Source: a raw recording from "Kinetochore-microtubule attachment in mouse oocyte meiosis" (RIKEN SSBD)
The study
The authors use live imaging of mouse oocytes to ask how the stability of kinetochore-microtubule attachments is regulated during meiosis I, including the parts played by Aurora B/C kinase and PP2A-B56 phosphatase.

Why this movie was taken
The set compares oocytes expressing mNeonGreen-Nsl1, PP2A-B56ε-mNeonGreen or PP2A-B56ε-mNeonGreen-Nsl1. Nsl1 is a kinetochore protein, so the double fusion was presumably designed to place the phosphatase subunit at kinetochores. Which construct this oocyte had is not recorded; the file name lists more than one. Left panel: confocal fluorescence, maximum projection of 17 planes 1.5 µm apart; green is the fusion, magenta is H2B-mCherry (chromosomes). Right panel: transmitted light, middle plane only. 0.068 µm per pixel, field 30 µm. There are 60 frames, about 15.1 min apart, from 0 to 891.4 min; the stage at time 0 is not recorded. Five frames are missing and black. Whole-field jumps are probably microscope re-centring. Images are smoothed, gamma 0.8, with fixed contrast per channel; bleaching is uncorrected. Depth is lost in the projection, and microtubules are not labelled.

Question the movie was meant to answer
Where is the green fusion relative to the chromosomes over time, and how do chromosome arrangement and any division proceed in an oocyte expressing it?

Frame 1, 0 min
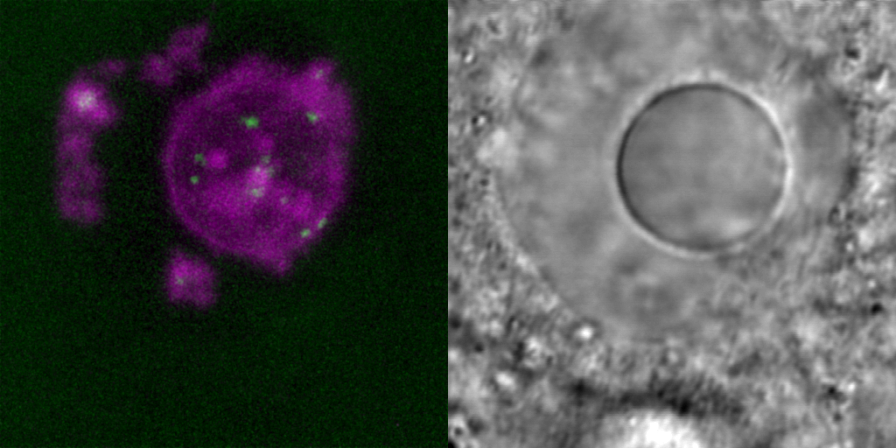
This is a fully grown mouse oocyte still in prophase I, with its nucleus, the germinal vesicle, intact; whether it is still arrested or is about to resume meiosis cannot be told from an intact nucleus alone. In transmitted light, smooth nucleoplasm is set off from granular cytoplasm and encloses a large round nucleolus about 11 µm across. H2B-mCherry shows chromatin wrapped around that nucleolus as a shell, with further clumps elsewhere in the nucleus. In other work, such a surrounded nucleolus marks oocytes that are largely transcriptionally silent and competent to resume meiosis.

The fusion sits in about a dozen small foci on or beside chromatin, several around the nucleolus, with little signal elsewhere. These are probably centromeres, which often cluster in prophase, so one focus may hold several. Focal enrichment suits a construct carrying Nsl1, part of the Mis12 complex of the outer kinetochore, but does not identify which fusion is present.

When meiosis resumes, the envelope normally breaks down, bivalents condense and a spindle assembles without centrosomes. Aurora B/C phosphorylates kinetochore proteins and destabilizes microtubule attachments, while PP2A-B56 opposes it (PMC7072534). Holding extra phosphatase at kinetochores could therefore stabilize attachments early, including wrong ones. The experiment can test this through alignment and segregation, though attachments themselves are unseen. No spindle should be engaging these chromosomes yet, because the envelope still separates them from the cytoplasm.

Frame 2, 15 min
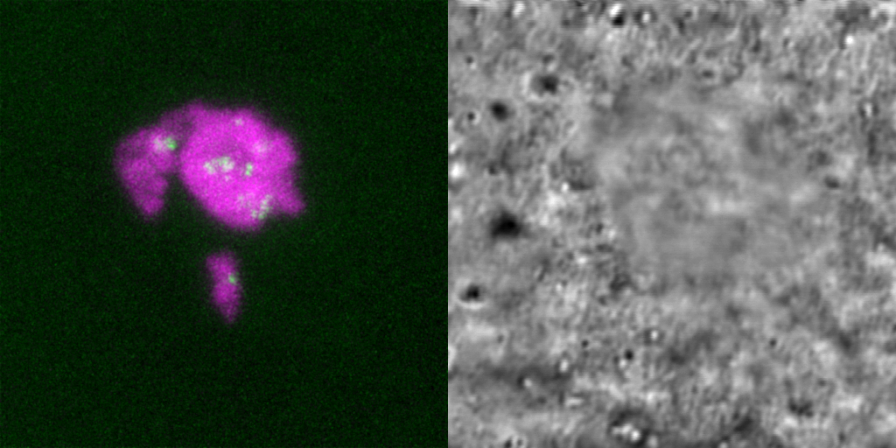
The oocyte has resumed meiosis, and germinal vesicle breakdown falls within this interval. Transmitted light no longer shows the nuclear boundary or the nucleolus, only a smooth, ill-defined patch that granular organelles have not yet filled. A focus shift alone could hide both, but the chromatin has changed too: the shell about 12 to 13 µm wide has contracted into a compact mass about 8 µm across, with denser H2B-mCherry. Cdk1–cyclin B normally drives this step by dismantling lamina and nucleolus while condensin compacts chromatin. Loss of the nucleolus probably lets its chromatin shell collapse inward.

Individual bivalents are not yet resolved, and one chromatin piece remains separate. The fusion stays on chromatin, now as clusters of small dots, probably grouped kinetochores drawn together by the collapse; newly recruited fusion could also contribute. With the envelope apparently gone, cytoplasmic microtubules can now reach the kinetochores, although no spindle-like arrangement is evident.

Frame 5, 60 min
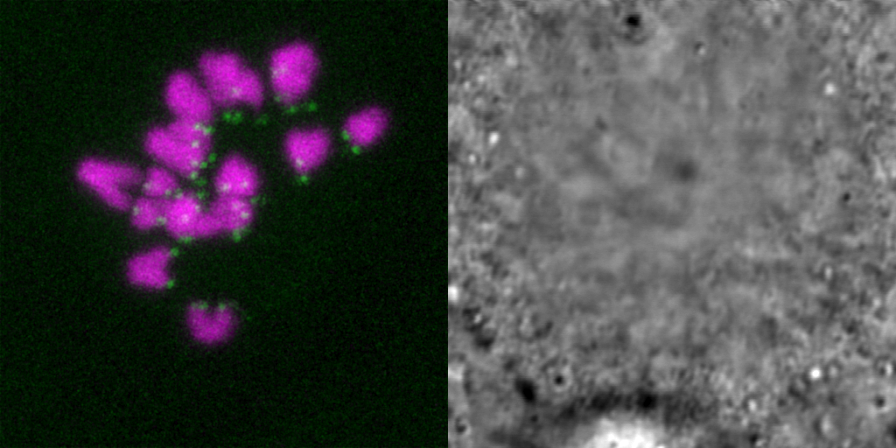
The oocyte is in early prometaphase, turning its condensed chromatin mass into separate bivalents. The mass is lobed by 30 min, splits by 45 min and is spread over about 20 µm at 60 min, with many bivalents distinct and some still overlapping. Condensin probably finishes compaction while microtubule forces disperse them.

The fusion clusters have broken up into several dozen fine dots, supporting the earlier idea that each focus held several centromeres. Dots mostly lie on the bivalent edges facing a shared interior, with arms pointing outward. In other mouse oocytes, a microtubule ball forms here and pushes arms outward while kinetochores engage its surface; that probably explains this polarity. A widened granule-poor zone fits a growing microtubule mass but does not prove one.

The isolated piece is now U-shaped, its dots at the tips facing the group, so its homologous centromeres are not yet on opposite sides. No alignment is visible, which is normal this early and says nothing yet about phosphatase effects.

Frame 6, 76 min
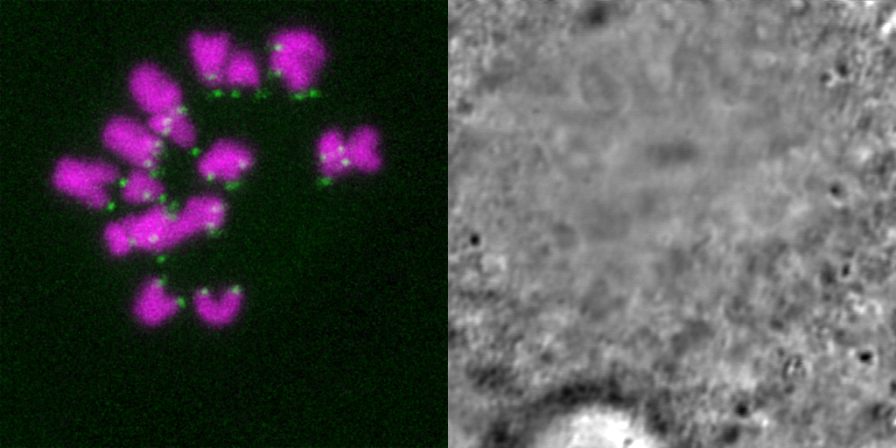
The bivalents are being sorted into a loose shell or ring, with their kinetochores still gathered on its inner side. Relative to one another, the groups move apart: the gap between the central bivalents and the pair farthest to the side grows from about 2 to 4 µm, while overall spread increases only slightly, to about 22 µm. Movement is individual rather than uniform, since that outlying pair and the two bivalents at the opposite edge have each drawn closer together.

Many fusion dots face the cleared interior, and several bivalents show two groups side by side, most clearly the U-shaped one. Its homologous kinetochores therefore still point the same way, not toward opposite poles. In other mouse oocytes, chromosomes form such a belt around the growing microtubule mass before biorientation, with kinetochores often contacting microtubule sides. Similar pushing and sliding probably act here, but flattening in projection hides depth. One bivalent appearing inside may lie above or below the others. No spindle axis or plate is evident.

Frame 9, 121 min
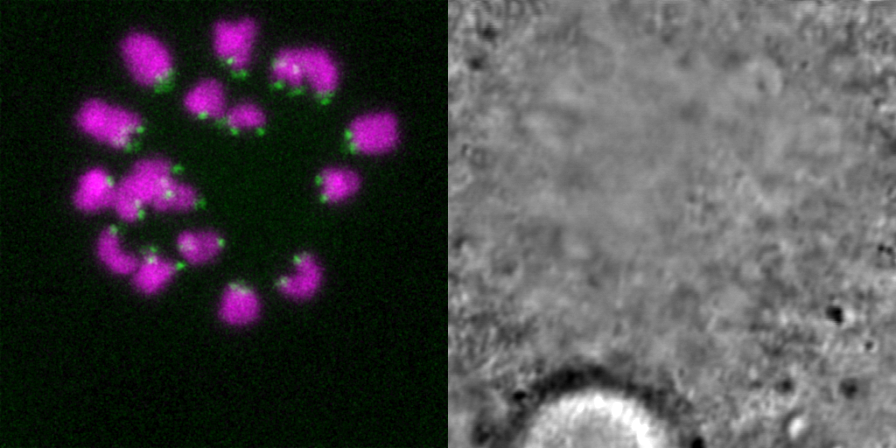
The bivalents have spread around the microtubule-organizing region into a clearer prometaphase ring. Its outer span stays near 22 µm, so they have redistributed rather than simply dispersed. The outlying pair has separated, bivalents have spaced out along the formerly sparse side, and the one sitting toward the centre at 76 min no longer occupies that space. Because the projection includes planes above and below, an interior about 8 µm wide without chromosomes favours a ring viewed roughly end-on over a complete shell, refining the earlier reading. This fits the prometaphase belt known in mouse oocytes.

Fusion dots still line the inner edges, while arms point outward. Kinetochores probably slide over a central microtubule mass as chromokinesins push arms away. Several bivalents, including the U-shaped one, still show paired inward dots. If the future spindle axis runs through depth, a stretched bivalent could look compact, so biorientation cannot be judged for all. No plate or segregation is visible.

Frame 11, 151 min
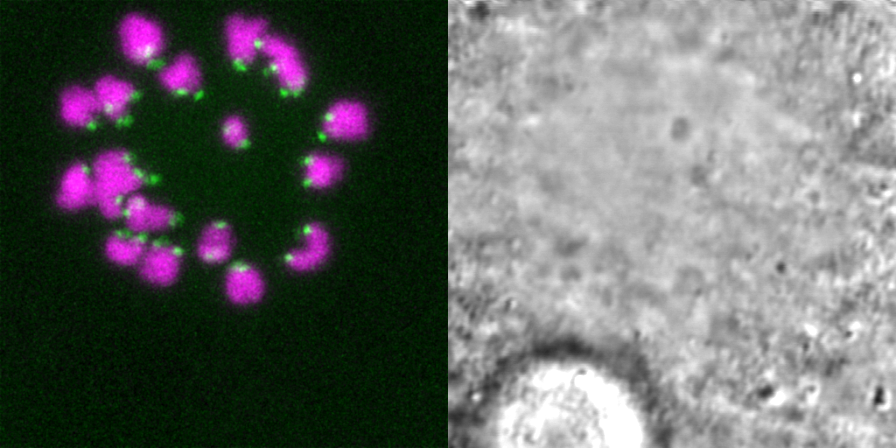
The oocyte remains in prometaphase, holding its ring of bivalents while individual ones reorient. The ring narrows only slightly, to about 20 to 21 µm. A small bivalent leaves its neighbour, their spacing rising from about 3 to 5 µm, and drifts into the cleared interior with fusion dots on opposite sides. It may be riding over the microtubule mass, above or below the ring, rather than entering it; either way, the empty interior I used to favour a ring was temporary, so that argument is weaker.

On the opposite side, a bivalent with dots at both ends turns by roughly a right angle, mostly by 136 min, and now lies radially. Its homologous kinetochores are probably being pulled or slid by different microtubules, but these two bivalents share no axis, so this is not evidence of stable biorientation. The U-shaped one still points both tips inward. Spindle poles are probably not yet organized along one axis in this view, and no plate has formed.

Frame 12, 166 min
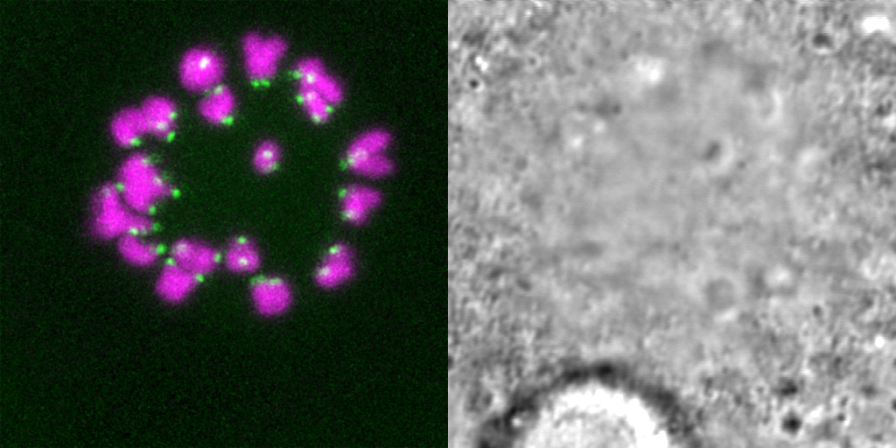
The oocyte remains in prometaphase, with its bivalents still exchanging places within a ring about 20 to 21 µm across. Allowing for the shared shift of the field, one outer bivalent slides roughly 2 µm along the ring, and those in the crowded group beside it rearrange, though crossing paths make some identities uncertain. The small bivalent in the interior hardly moves, so its inward drift has stalled.

Fusion dots on that bivalent and on the radial one draw closer in projection, from about 1.5 to 0.9 µm and 2.1 to 1.4 µm. The U-shaped bivalent becomes more compact, and the sliding one now has a dot over its centre. These bivalents are probably tilting into depth, although reduced pulling could also bring homologous kinetochores together. Tilting would fit a spindle axis forming through depth, but many other dots still face inward, so neither general biorientation nor premature stabilization can be inferred. There is no plate or segregation.

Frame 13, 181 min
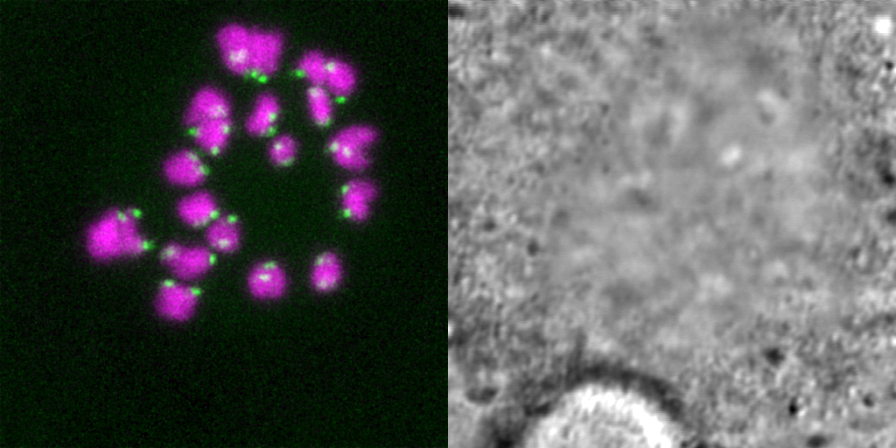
The oocyte is remodelling its prometaphase belt unevenly. Several bivalents on the crowded flank move inward by about 3 µm, although crossings make exact identities uncertain, while the opposite flank hardly moves. The gap between these flanks narrows from about 12 to 9 µm, and the main ring becomes about 15 by 20 µm. A large chromatin mass, probably one or two bivalents, stays outside with its fusion dots facing the group. Its kinetochores may still be linked to microtubules there, but it has not followed its neighbours.

The microtubule mass is probably reshaping or elongating beneath the belt; tilt of the whole belt could also narrow it in projection. Separation of the crowded bivalents reveals some with fusion dots at opposite ends, including a rod with dots about 2 µm apart, consistent with tension between homologous kinetochores. Others keep paired inward dots, and these axes differ, so general biorientation is not established. No plate or segregation is visible.

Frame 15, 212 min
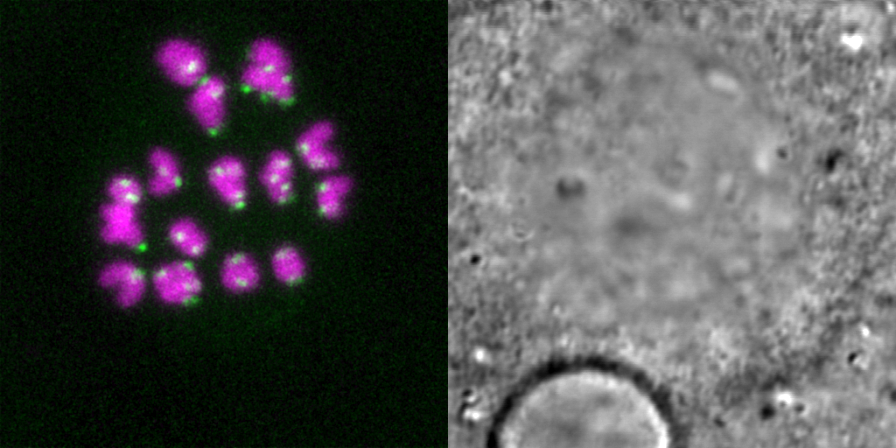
The oocyte replaces its prometaphase ring with a more compact, scattered array, perhaps the start of organizing bivalents along one spindle axis. Overall spread falls from about 20 to 17–18 µm. Bivalents move through the former cleared interior, leaving smaller gaps. The large outlying mass holds its distance until 196 min, then moves inward by roughly 2.5 µm relative to nearby bivalents, showing that it was not permanently stranded.

Several bivalents carry fusion dots at opposite ends, about 1.5 to 2.3 µm apart, with their axes now similar. Two at one edge keep their arms outward, yet their inner dots are also separated along roughly this direction. Microtubule pulling is probably stretching homologous kinetochores towards opposite sides of an elongating spindle, although reorientation of the whole assembly could contribute. This in-plane axis weakens my 166-min suggestion of a spindle running through depth.

Bivalents remain spread along this apparent axis, so partial biorientation precedes any plate here. No homologues have visibly segregated.

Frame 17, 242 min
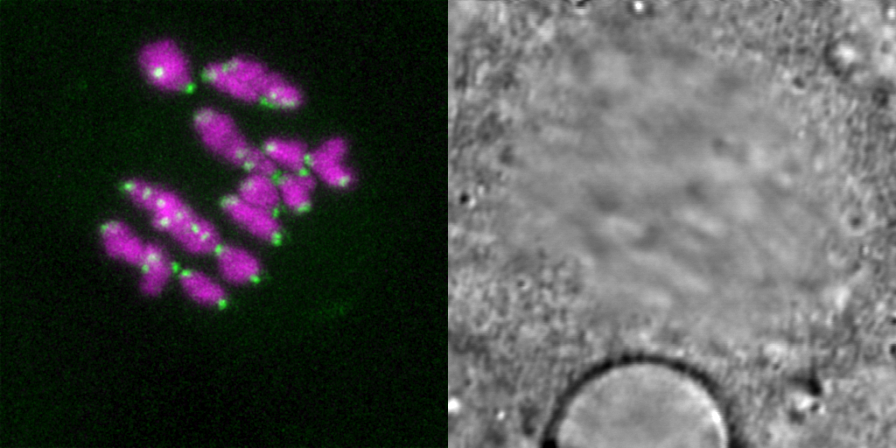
The oocyte now appears to have a bipolar spindle and is pulling homologous kinetochores strongly apart within its bivalents. Fusion dots at opposite ends, about 1.5 to 2.3 µm apart at 212 min, reach roughly 2.4 to 2.9 µm at 227 min and 3 to 4.5 µm now, while the chromatin stretches into near-parallel rods. Their common axis also swings by some 20° or more, so the spindle is probably turning too. Tilt into the image plane may add to the lengthening, but faint fibrous streaks in transmitted light run along the same axis, which supports aligned spindle microtubules. So do two faint fusion streaks lying beyond the chromosomes at opposite ends of this axis, about 23 µm apart and much weaker than the kinetochores; they are probably spindle poles.

Most resolvable bivalents now look bioriented, and chiasmata probably resist the pull. The longest body, about 7 µm with many dots, is probably several overlapping bivalents rather than separating homologues. Bivalents remain staggered without a plate. Such stretching within four hours of envelope breakdown would fit early-stabilized attachments, but the unknown construct and lack of a control here prevent attributing it to PP2A-B56.

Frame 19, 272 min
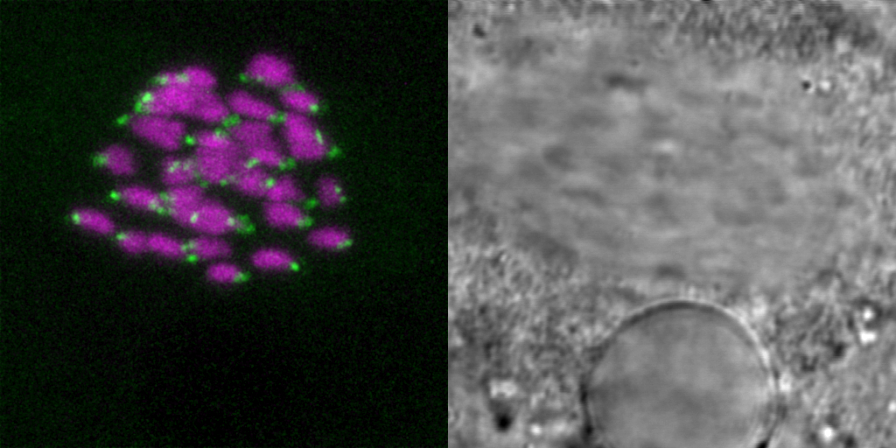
The oocyte has probably entered anaphase I, splitting its bivalents into homologues without having formed a metaphase plate. At 257 min most are still rods with fusion dots at both ends, stretched further still: pairs about 3 to 4.5 µm apart at 242 min now reach roughly 3.5 to 5.5 µm. The faint fusion streaks that probably mark the poles lie along the same axis, about 25 µm apart. By 272 min more than 20 chromatin bodies are resolvable, close to 30, too many for the 20 intact bivalents of a mouse oocyte. Many are shorter, about 2 to 3 µm, with dots at only one end. Bodies on opposite flanks mostly lead with dots toward opposite sides, as when microtubules pull homologues poleward with their arms trailing.

The anaphase-promoting complex has probably activated separase, which cuts arm cohesin; force tearing weakened cohesion is an alternative. Because the bivalents were staggered, the two sets still intermingle, and central overlaps may hide unseparated ones. The axis keeps rotating.

Anaphase some 4 to 4.5 hours after envelope breakdown is early for mouse oocytes, where it usually takes longer. Prematurely stable attachments satisfying the spindle checkpoint would explain this, but the construct remains unknown.

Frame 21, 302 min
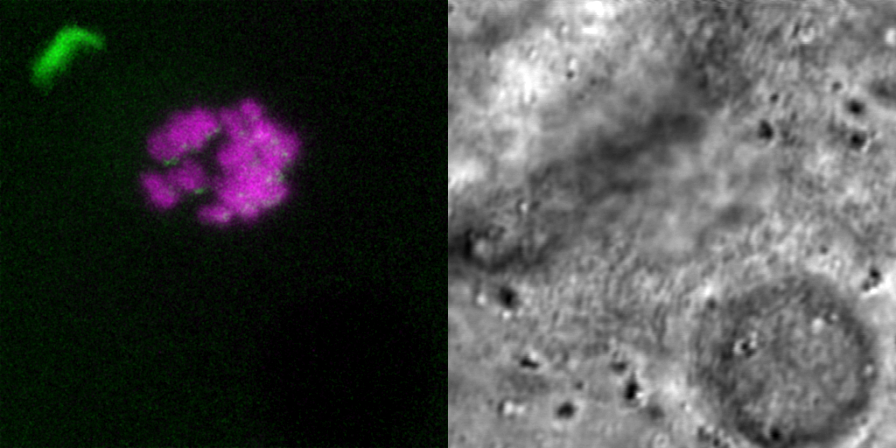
The oocyte has completed visible anaphase I movement and is probably finishing cytokinesis, confirming my earlier reading. By 287 min a set of short chromosomes has separated from partners mostly outside the field. Many retained chromosomes carry fusion dots on the side away from the spindle midzone, as expected when kinetochores lead poleward. By 302 min they have gathered into a mass about 10 µm across. Equal segregation cannot be judged with the other set out of view.

The fusion dims at kinetochores and appears between the sets as streaky patches spanning about 10 µm, which then become one bent bar about 5 µm long. It is probably binding midzone microtubule bundles that a contractile ring squeezes into a midbody; the furrow and polar body are not clear. In other cells, PP2A-B56 is thought to be held at kinetochores by BubR1 until anaphase and then redirected to KIF4A at the central spindle (PMC12357305), which matches this switch. This favours a B56ε-containing construct over Nsl1 alone, without proving it. Falling Cdk1 activity probably permits the shift.

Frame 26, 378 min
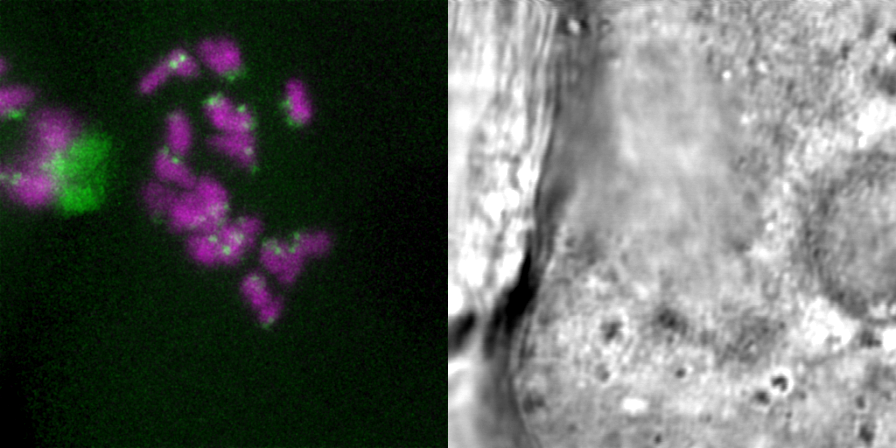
The oocyte has left meiosis I and is entering meiosis II, scattering its retained chromosomes without forming a nucleus. They first clump to about 7–8 µm across by 317 min, send out arms from 347 min, loosen by 363 min and are spread over nearly 20 µm at 378 min, still condensed. Fusion dots become clearer again, often as close pairs that are probably sister kinetochores. Falling and then rising Cdk1 activity would explain both the loss and the return. The chromosomes lie in a granule-poor zone beneath the cortex, probably around a new spindle, but no plate is visible.

The other set is now in view, apparently beyond the oocyte's edge, which supports polar body extrusion. The fusion between the sets broadens from a bar into a patch about 4–5 µm wide beside the outer set, then dims. This refines the midbody picture: in other mouse oocytes the meiotic midbody has a ring and a cap that bulges toward the polar body (PMC10654508), so a broad patch on that side fits a maturing midbody whose signal then fades, although a changed viewing angle could widen it too.

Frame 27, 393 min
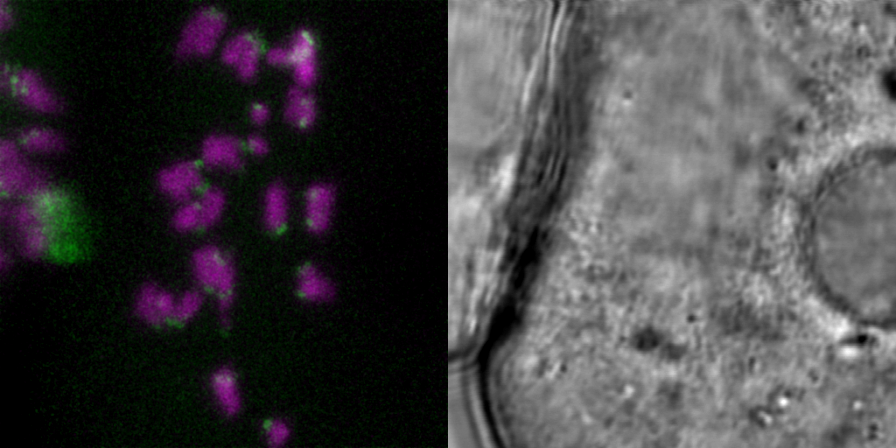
The oocyte is dispersing its meiosis II chromosomes further rather than gathering them on a plate. Their spread parallel to the cortex grows from about 20 to at least 30 µm, now reaching both edges of the field, while their depth beneath it stays near 13 µm, and clumped chromosomes separate into about 20 bodies. Overlap prevents an exact ploidy count. Two bodies near the middle of the array are only about 1–1.5 µm across; they could be chromosomes seen end-on or sister chromatids that separated early. A third small one is probably cut off by the field edge.

Fusion dots still sit at chromosome edges or ends, facing no common side, so a shared spindle axis is not evident. Microtubules probably push or slide the chromosomes along an expanding, poorly focused array. Two chromosomes now seem to lie beyond the granule-poor zone, which weakens my idea that one new spindle surrounds the whole set, although that zone is seen in just one plane.

The polar-body chromosomes also loosen, so both sets remain condensed. The midzone remnant beside them dims further, as expected if its microtubule bundles are disassembling.

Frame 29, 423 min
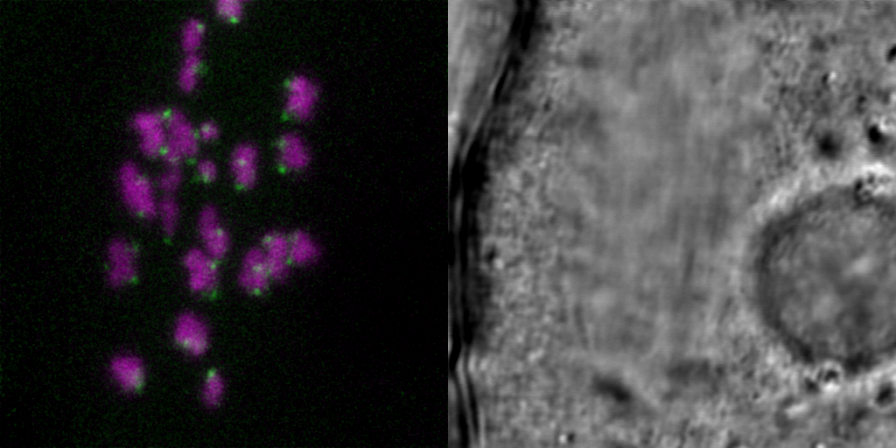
The oocyte now appears to be building an elongated meiosis II spindle lying parallel to the cortex, although its chromosomes still form no plate. In transmitted light, the granule-poor zone lengthens to at least 24 µm, about 13 µm wide, and faint streaks run along it, probably aligned microtubule bundles. This revises my 393-min reading: a shared axis is emerging, and most chromosomes do fit one array.

Chromosomes on both flanks turn fusion dots inward and arms outward. Some show paired dots about 2 µm apart along the streaks, probably sister kinetochores pulled toward opposite poles. Others lack this orientation, so biorientation is partial. As in meiosis I, it seems to precede alignment.

Two tiny bodies near the middle, each with fusion dots, stay paired along the axis about 2.5 µm apart. They could be prematurely separated sister chromatids. Chromosomes at one end draw inward by roughly 1–3 µm, but the other end is out of view, as is the polar-body set, so overall shortening cannot be judged.

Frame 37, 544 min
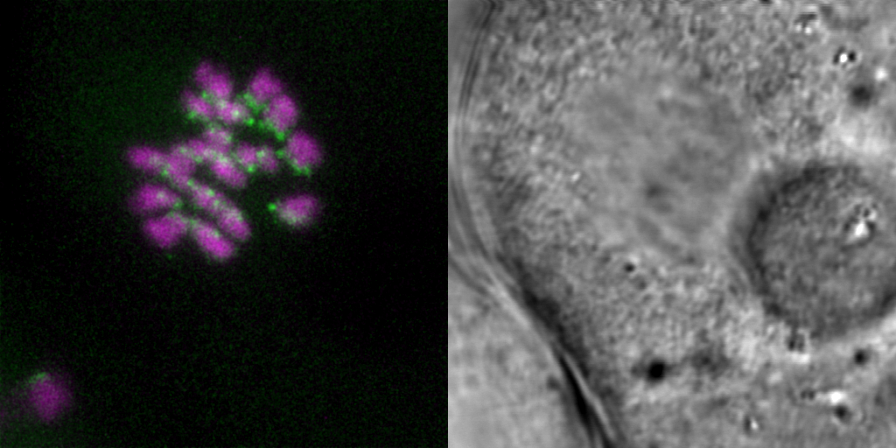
The oocyte has gathered most of its meiosis II chromosomes into a plate, which then loosens along the spindle axis. At 438 min chromosomes still spread over about 19 µm. By 468 min most form a band about 13–14 µm long and 6 µm wide, lying across the transmitted-light streaks, which now run obliquely. Alignment was thus quick once a shared axis existed; chromokinesins and balanced kinetochore pulling probably drove it. One chromosome lags about 6–7 µm from the band's midline and stays 6–8 µm away throughout.

From 499 to 544 min the band keeps its length but widens to about 9 µm. Several chromosomes stand as parallel rods along the spindle axis with fusion dots between their arms, and oblique streaks are visible at 544 min, so the plate is not seen face-on. The shorter, rounder granule-poor zone suggests partial tilt, which, with staggering of chromosomes along the axis, would widen the band.

Fusion signal over the chromosome arms also rises, roughly threefold relative to H2B-mCherry since 423 min. More fusion may be binding chromatin; dispersal from kinetochores is less likely, because the dots do not fade.

Sisters have not visibly segregated; metaphase II arrest is expected without fertilization. The tiny paired bodies can no longer be distinguished. Polar-body chromatin back in view is a compact mass.

